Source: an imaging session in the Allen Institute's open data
# Thin sheets of mouse visual cortex treat the same picture differently

Two sheets of neurons lie 37 µm apart in the primary visual cortex of one mouse. Under the microscope they look much alike, both packed with small round cells. Yet the upper sheet answers a repeated picture almost 50 ms sooner than the lower one, and over a third of its cells fire when a picture disappears, against 4% in the sheet below. Deeper still, larger cells are fast again.

These tiers also differ in what they hold constant. Partway through the session the mouse largely gave up its task and began to run. The two middle sheets then almost completely reshuffled their picture preferences, while the large deep cells mostly kept theirs. The cells near the surface stood out in a third way: they cared most about whether a picture differed from the one before.

## The circuit and the experiment

In the textbook account, signals from the eye pass through the thalamus to layer 4 of the cortex. Layer 4 drives layers 2 and 3 above it, and the large cells of layer 5 send the result to the rest of the brain.

This six-month-old female mouse made a fast calcium indicator, jGCaMP8s, concentrated in the cell bodies of both excitatory and inhibitory neurons. The two classes cannot be told apart here. Two-photon imaging followed 3,294 neurons in a column 400 µm wide, at eight depths from 42 to 306 µm, about eleven times a second. A "sheet" is one of these optical slices, and "activity" means firing estimated from the calcium signal.

The mouse was in training on a change-detection task. One of eight natural images flashed for 250 ms, followed by 500 ms of grey, over and over. Licking within 750 ms of an image change earned water. The hour held 4,806 flashes and 251 changes. Five minutes of steady grey came before and after it, and ten repeats of a short film ended the session.

In the first 20 minutes the mouse barely walked, and caught 24 of 35 test changes, though it also licked at 28% of repeats. In the last half hour it ran at about 26 cm/s and caught 20 of 153. All the measurements come from this one session.

## Two fast tiers, with a slow one between

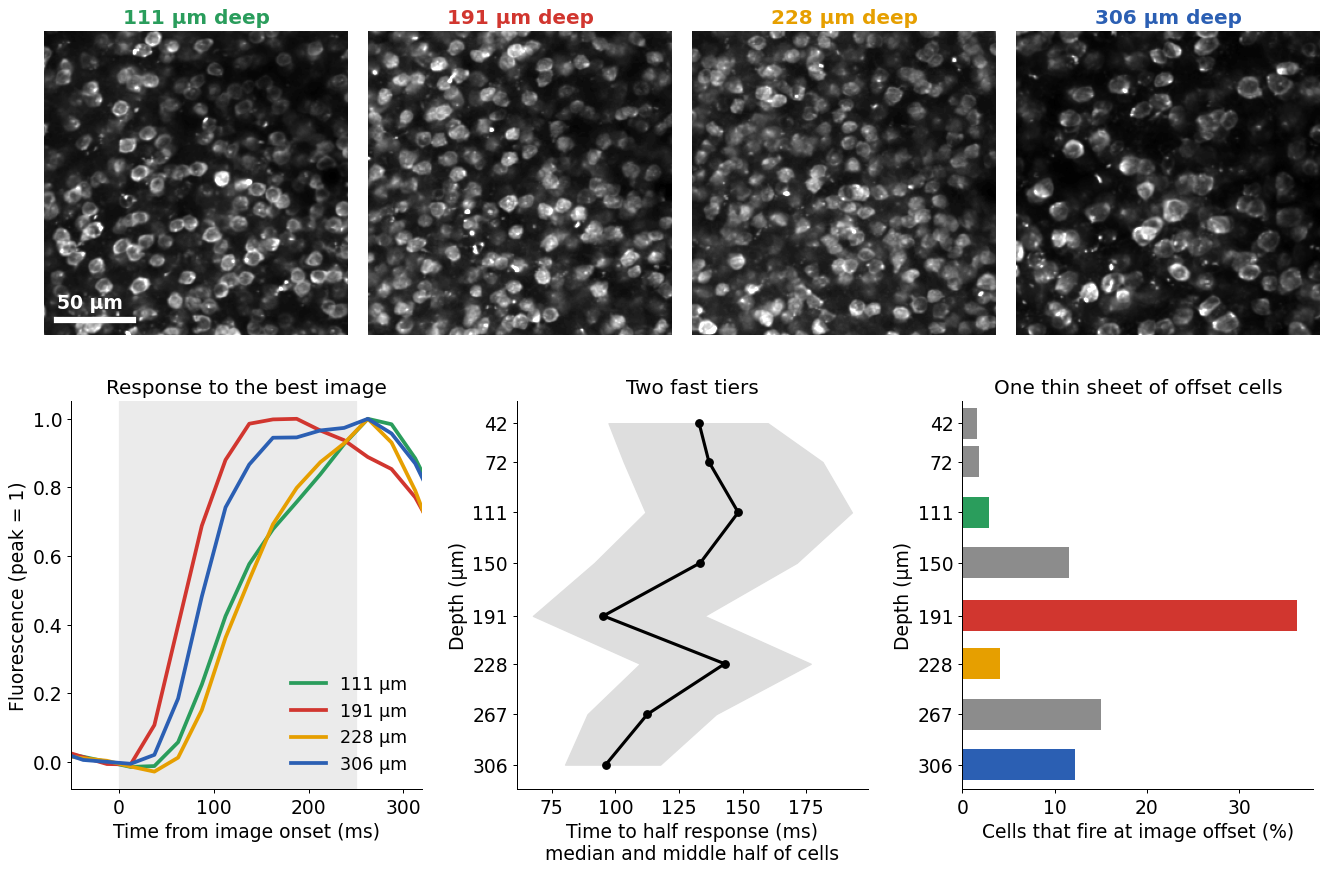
On repeated flashes, cells at 191 µm reached half of their response to their best image in a median of 95 ms. Cells at 111 µm took 148 ms, and those at 228 µm took 143 ms. Below that the order reversed, with 113 ms at 267 µm and 96 ms at 306 µm. These times include the rise of the indicator, so the differences mean more than the absolute values.

Speed was a dependable trait of each cell, with a rank correlation of 0.90 between separate sets of trials. Every sheet held both fast and slow cells, and depth accounted for about 12% of the variation. Still, the sheet at 191 µm led the one at 228 µm for all eight images, during both slow walking and fast running, and among cells with equally large responses. For a newly changed image its lead narrowed to about 30 ms. On repeats it also led the cells at 150 µm by 38 ms, although those two depths were scanned at the same instant.

Cell size set apart the deep tier but not the fast middle sheet. From 111 to 228 µm, cell bodies were crowded and about 90 µm² in cross-section, whatever their speed. At 306 µm they were sparser and measured 127 µm².

In rodent whisker cortex, layer 4 and lower layer 5 fire first because the thalamus drives both directly (Constantinople and Bruno, 2013). The simplest reading is that the same plan appears here: layer 4 near 191 µm, a slower zone at its lower border or in upper layer 5, and a second thalamus-driven tier below. The stated depths argue against this, since layer 4 is usually placed near 350 µm (O'Herron and colleagues, 2020). The cortex may have been thin or compressed under the window, or the depth readings may be too small. The tiers are measured, but their layer names are an inference.

## One sheet reports that the picture has gone

At 191 µm, 209 of 577 cells (36%) gave a brief burst when at least one of the images ended, peaking about 90 ms after it vanished. The share was 4% at 228 µm, 12% at 150 µm and 3% or less above that. In the two deepest planes it was 12 to 15%, and the bursts there were seldom strong. The tissue immediately around the bursting cells at 191 µm barely brightened.

These cells did not specialise in endings. Four in five also responded to the onset of some image, and they were the quickest in their sheet, reaching half response in 69 ms against 111 ms for their neighbours. But it was usually the appearance of one picture and the disappearance of another that excited them. Their onset and offset preferences were unrelated, or at most slightly opposed. The same picture was best for both in only about one cell in eight, as chance would give.

A classical simple cell would also prefer different pictures at onset and offset. Such a cell adds up brightening and darkening over small patches of the visual field. Removing a picture reverses every local change that showing it produced, so the removal of a badly matched picture is a good stimulus. That predicts a clearer opposition than these cells showed, and receptive fields were not mapped, so it is only a possible explanation. Whatever its source, little of the burst appeared in the cells above.

## The column pauses, then carries the picture in a different pattern

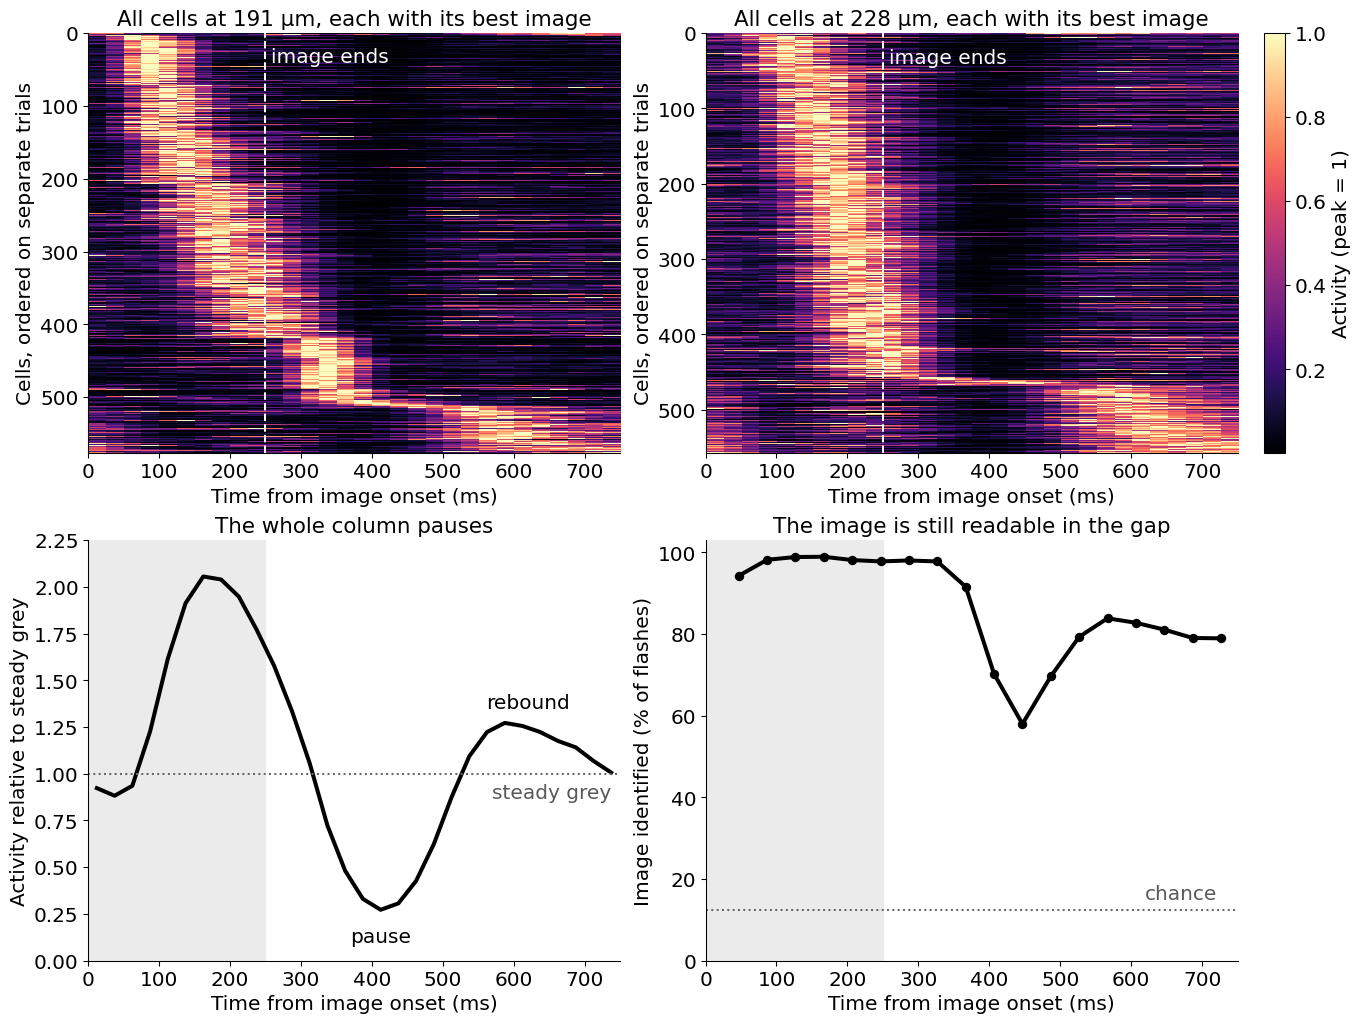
Just after the offset cells fired, nearly everything else went quiet. Between about 130 and 220 ms after each image ended, activity fell to 32% of its level on a steady grey screen. It dropped below that level in 95% of cells, and the dip was present at every depth and in the raw fluorescence. All flashes lasted equally long, so the pause could be timed from either their start or their end.

Fatigue of the cells that had just fired cannot be the whole cause, because cells that the image had not excited still fell to 40% of their grey level. Nor can movement: the pause was at least as deep on 267 flashes when the mouse was motionless and not licking. A wave of inhibition, or a shared withdrawal of thalamic drive, is more likely. One guess is that the offset volley recruits inhibitory cells, although images with larger volleys did not leave deeper pauses.

Activity then rebounded to a peak about a quarter above the grey level, and 14% of all cells reached their highest activity in this late part of the gap. The rebound still carried the picture. From a single gap, the population identified which of the eight images had just been shown 92% of the time, compared with 99% during the image and 12.5% by chance. In the first gap after a change it named the new image 83% of the time and the old one 4%.

This was more than lingering calcium. The pattern of image preferences in the rebound correlated only 0.06 with the pattern during the image, though it correlated 0.69 with itself on other trials. The 715 cells with no detectable onset or offset response identified the image 76% of the time from their rebound alone. The two codes did overlap somewhat, more in the deep cells than in the middle sheets, and a readout tuned to the image period scored up to 36% in the gap.

The cells most active in the rebound were largely those most active on steady grey (rank correlation 0.70). The rebound therefore looks like background activity resuming, with a bias left by the last picture. That bias could be a passive after-effect, even one inherited from the retina. Delayed, selective reactivation also follows very brief gratings in mouse visual cortex (Funayama and colleagues, 2015). It may be a different phenomenon, since it tended to share the first response's preferences and was not evident after flashes longer than 200 ms. The rebound offers a trace that could bridge the gap, but nothing here shows that the mouse used it.

## Change is amplified above the fast sheet

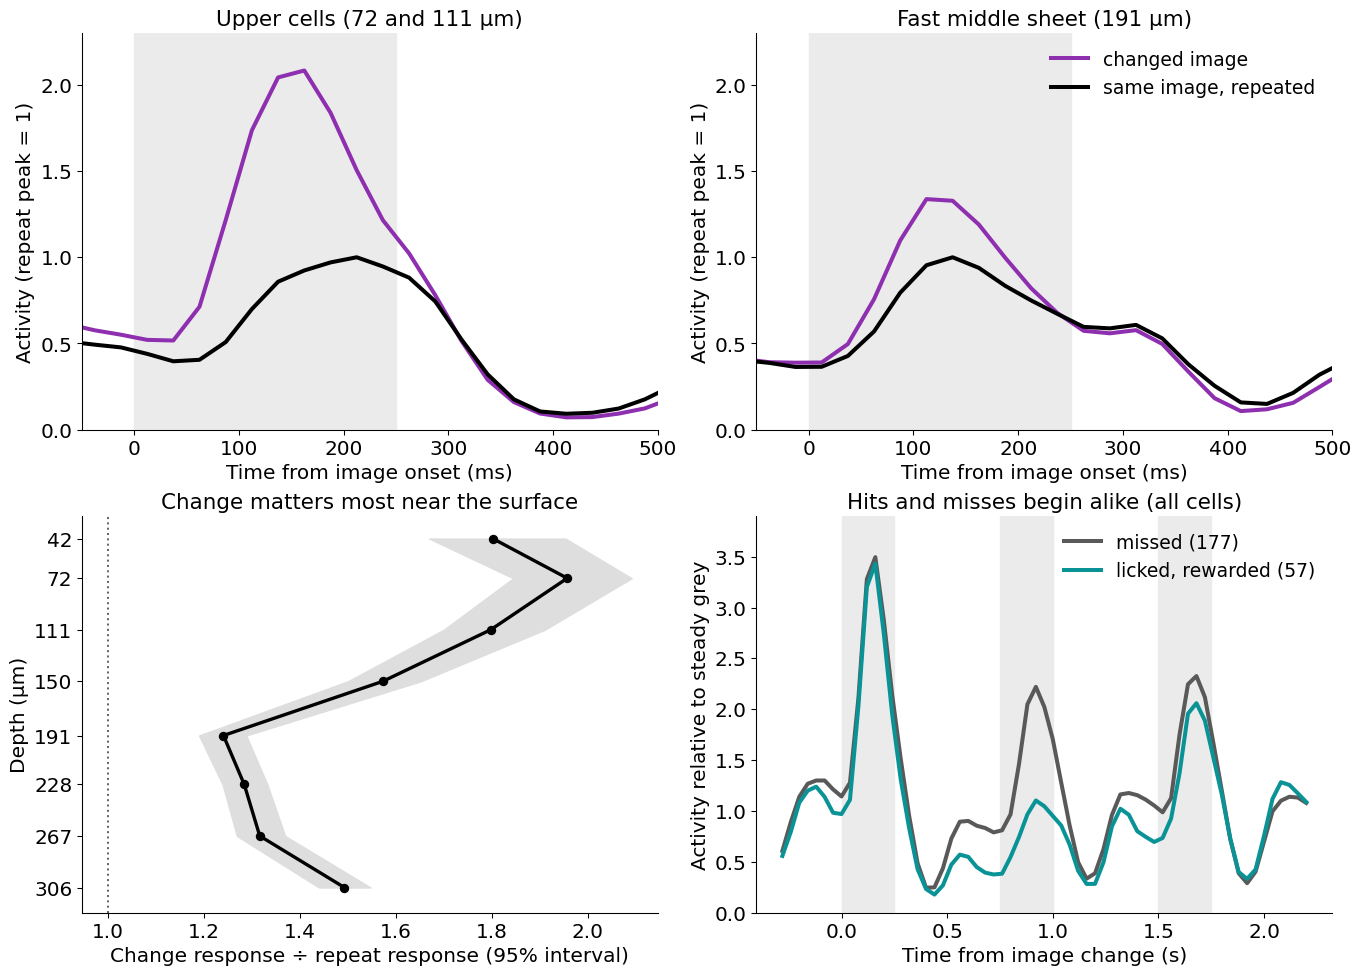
A changed image evoked more activity than the same image a few flashes later, which is a standard result in this task. What stands out here is how steeply the effect depended on depth. The ratio was 1.24 in the fast middle sheet, 1.57 at 150 µm, 1.80 at 111 µm and 1.96 at 72 µm. It was about 1.3 just below the fast sheet and 1.49 among the deepest cells. The upper cells exceeded the fast sheet for every image, and both early and late in the hour.

A single presentation used up the advantage. On trials without licking, upper cells gave 1.76 times their settled response to the first flash and 1.00 times to the second. Repetition also delayed them. Their activity peaked at about 150 ms for a changed image and 210 ms for a repeat, whereas the fast sheet rose at the same moment for both. Part of the slowness of the upper layers is therefore a consequence of having just seen the picture.

A likely mechanism is that the synapses carrying an image upward weaken after one use and have not recovered half a second later. A different image arrives over fresher synapses. Models with such depressing synapses reproduce neural responses and mouse errors in this task (Hu and colleagues, 2021). Electrode recordings have also found an added response to unexpected stimuli in layers 2 and 3 (Gallimore and colleagues, 2023, preprint). This session cannot separate adaptation from surprise.

## The cortex registers changes that the mouse lets pass

The first response to a change was about the same size whether or not the mouse caught it. For matched images, the ratio of hits to misses was 0.98 (95% interval 0.91 to 1.05), though most hits came early in the hour and most misses late. The population distinguished a change from a repeat on 97% of misses and 93% of hits, while wrongly flagging 4% of repeats.

Some missed changes even reached the legs. When running and not licking, the mouse briefly slowed by 4.5 cm/s after a change and by 1.3 cm/s after a repeat. It braked hardest for the images it most often reported. On 25 of the 177 misses it did lick, but too late for water. Most misses therefore probably reflect motivation, or a link from seeing to licking that was still weak.

Hits and misses parted later. From about half a second to one second after a rewarded change, the column's activity fell to 55% of its usual level, against 96% after a change that drew no lick. A quarter of all cells were clearly suppressed, and hardly any were excited. The level was 40% when the hit interrupted a run and 82% when the mouse was already nearly still.

Water was not needed for this dip. Activity fell to 66% on the 25 changes answered too late, and on slow hits it was already low before the reward arrived. Yet stopping without licking lowered it only to 88%, and stray licks at repeats did about as little during running and raised it at rest. The dip therefore went mainly with breaking off a run to answer a change. A signal tied to that action could suppress the cortex, or a blink or eye movement could interrupt its input.

## Middle cells change their preferences, deep cells keep theirs

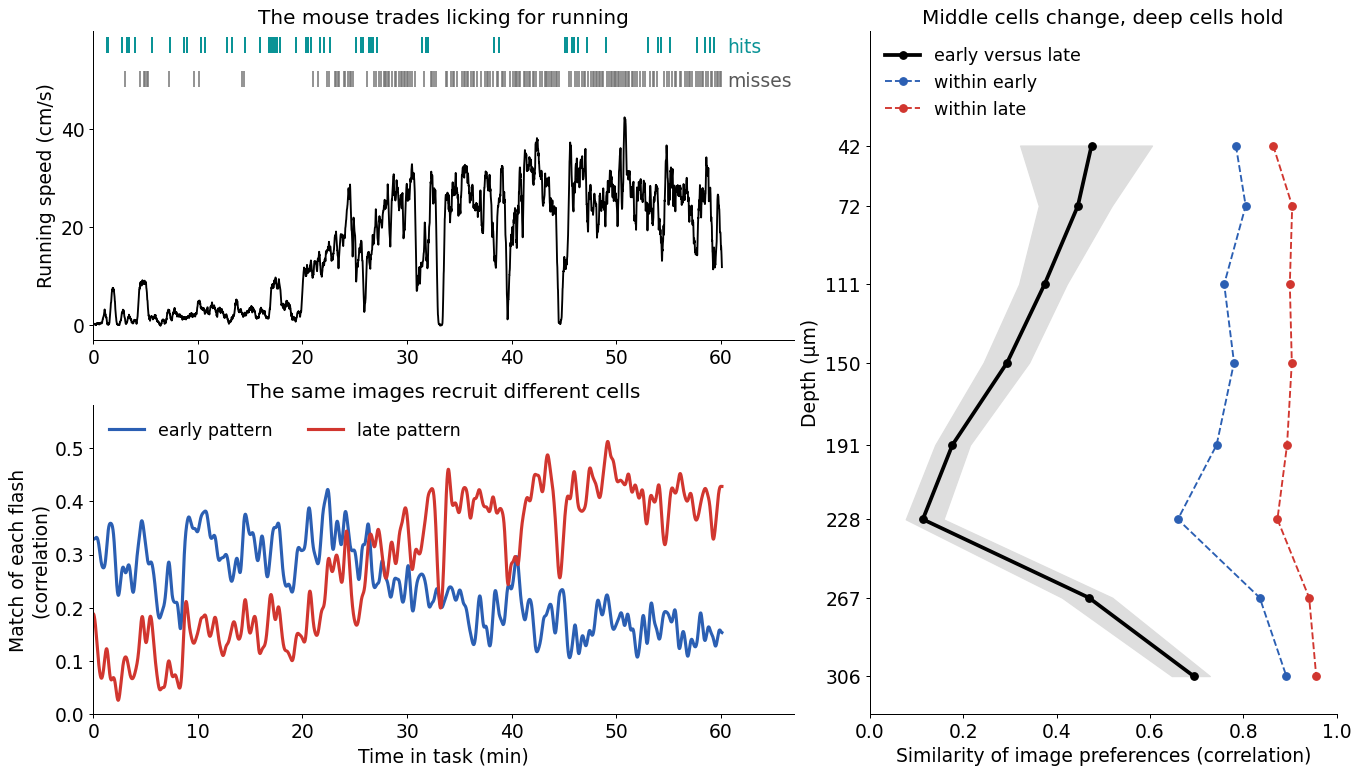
Within the first 20 minutes, or within the last 20, cells at every depth had repeatable image preferences, with correlations of 0.66 to 0.96 between separate trials. Between those two periods, the correlation collapsed to 0.18 at 191 µm and 0.11 at 228 µm. It was 0.37 at 111 µm, and it remained 0.69 at 306 µm. Only 19% of responsive cells at 228 µm kept the same favourite image, not far above chance, against about half at 306 µm.

This would matter to any circuit listening to them. A readout of 300 cells at 228 µm, tuned late in the hour, named 98% of other late images but only 40% of early ones. The same kind of readout at 306 µm still named 95% of the early ones.

The late pattern overtook the early one at about 26 minutes, as running built up. During the few later rests, the match to the late pattern halved, from 0.41 to 0.20. The early pattern recovered only slightly, from 0.17 to 0.23, so running alone does not account for the shift.

Drifting focus is an unlikely cause, since no sheet moved more than 1.5 µm in depth between the start and end of the session. Cells whose relative brightness stayed steadiest changed their preferences about as much as the rest, and the depth difference held among cells of equal size. The middle cells also kept their characteristic timing within the flash cycle. They still fired at much the same moments, but for different pictures.

My best guess is that the eye settled in a different position, or the pupil widened, as the mouse's state changed. A small shift of the picture on the retina would scramble the preferences of simple cells, which depend on exactly where edges fall. It would spare cells that pool over larger regions, as layer 5 cells are generally thought to do. No eye measurements were available to test this, and a real change in cortical processing remains possible. In either case, the deep tier gave a much steadier account of what was on the screen than the cells only 80 µm above it.

## Few cells at a time, but almost all in the end

Three quarters of the cells responded to the onset of at least one image, typically three of the eight. Each image recruited 13 to 38% of the population, and the strongest tenth of cells supplied about half of its response. Single flashes were far sparser. Only about 4% of cells rose clearly above their noise on a given repeat, and a typical responsive cell did so on one in ten showings of its best image. Smaller responses will have gone unseen.

The median cell produced seven large calcium transients a minute, with most cells between 1.5 and 14. A typical transient added about 130% to the resting fluorescence and was 0.2 to 0.3 s wide at half height. Such events are probably short bursts of spikes.

Most cells that ignored the eight images were still visual, since 78% of them followed the film, though often weakly. Only about 100 cells, 3% of the total, showed no response to images, changes, gaps or film. They made up 15% of the cells at 72 µm and under 1% from 191 µm down. They were dimmer than the others and produced about one transient a minute, so some may simply have been hard to measure. Responsiveness to gratings is also known to rise with depth (O'Herron and colleagues, 2020). Upper cells probably need a more particular stimulus to reach threshold.

## Neighbours share little

Depth shifted how a cell tended to respond, but sideways position said almost nothing about which picture it liked. Image preferences correlated 0.036 between cells 25 to 50 µm apart in a plane, and half that or less beyond 200 µm. A faint vertical kinship survived between planes more than 70 µm apart, too distant to contain the same cell. There the correlation was 0.012 for cells roughly above one another and about zero for cells far to the side, a small difference but well beyond chance.

Flash-to-flash fluctuations were also weakly shared, falling from 0.023 for near pairs to 0.015 for distant ones. Preference mattered more than distance: similarly tuned pairs correlated about 0.04 and oppositely tuned pairs about 0.01. This fits the known intermingling of preferences in mouse visual cortex, with common input linking like cells and the gradual map of visual space adding a slight local bias. Small eye movements could contribute too. Within this column, cells for every picture are mixed together, while speed, sensitivity to change and stability are arranged by depth.

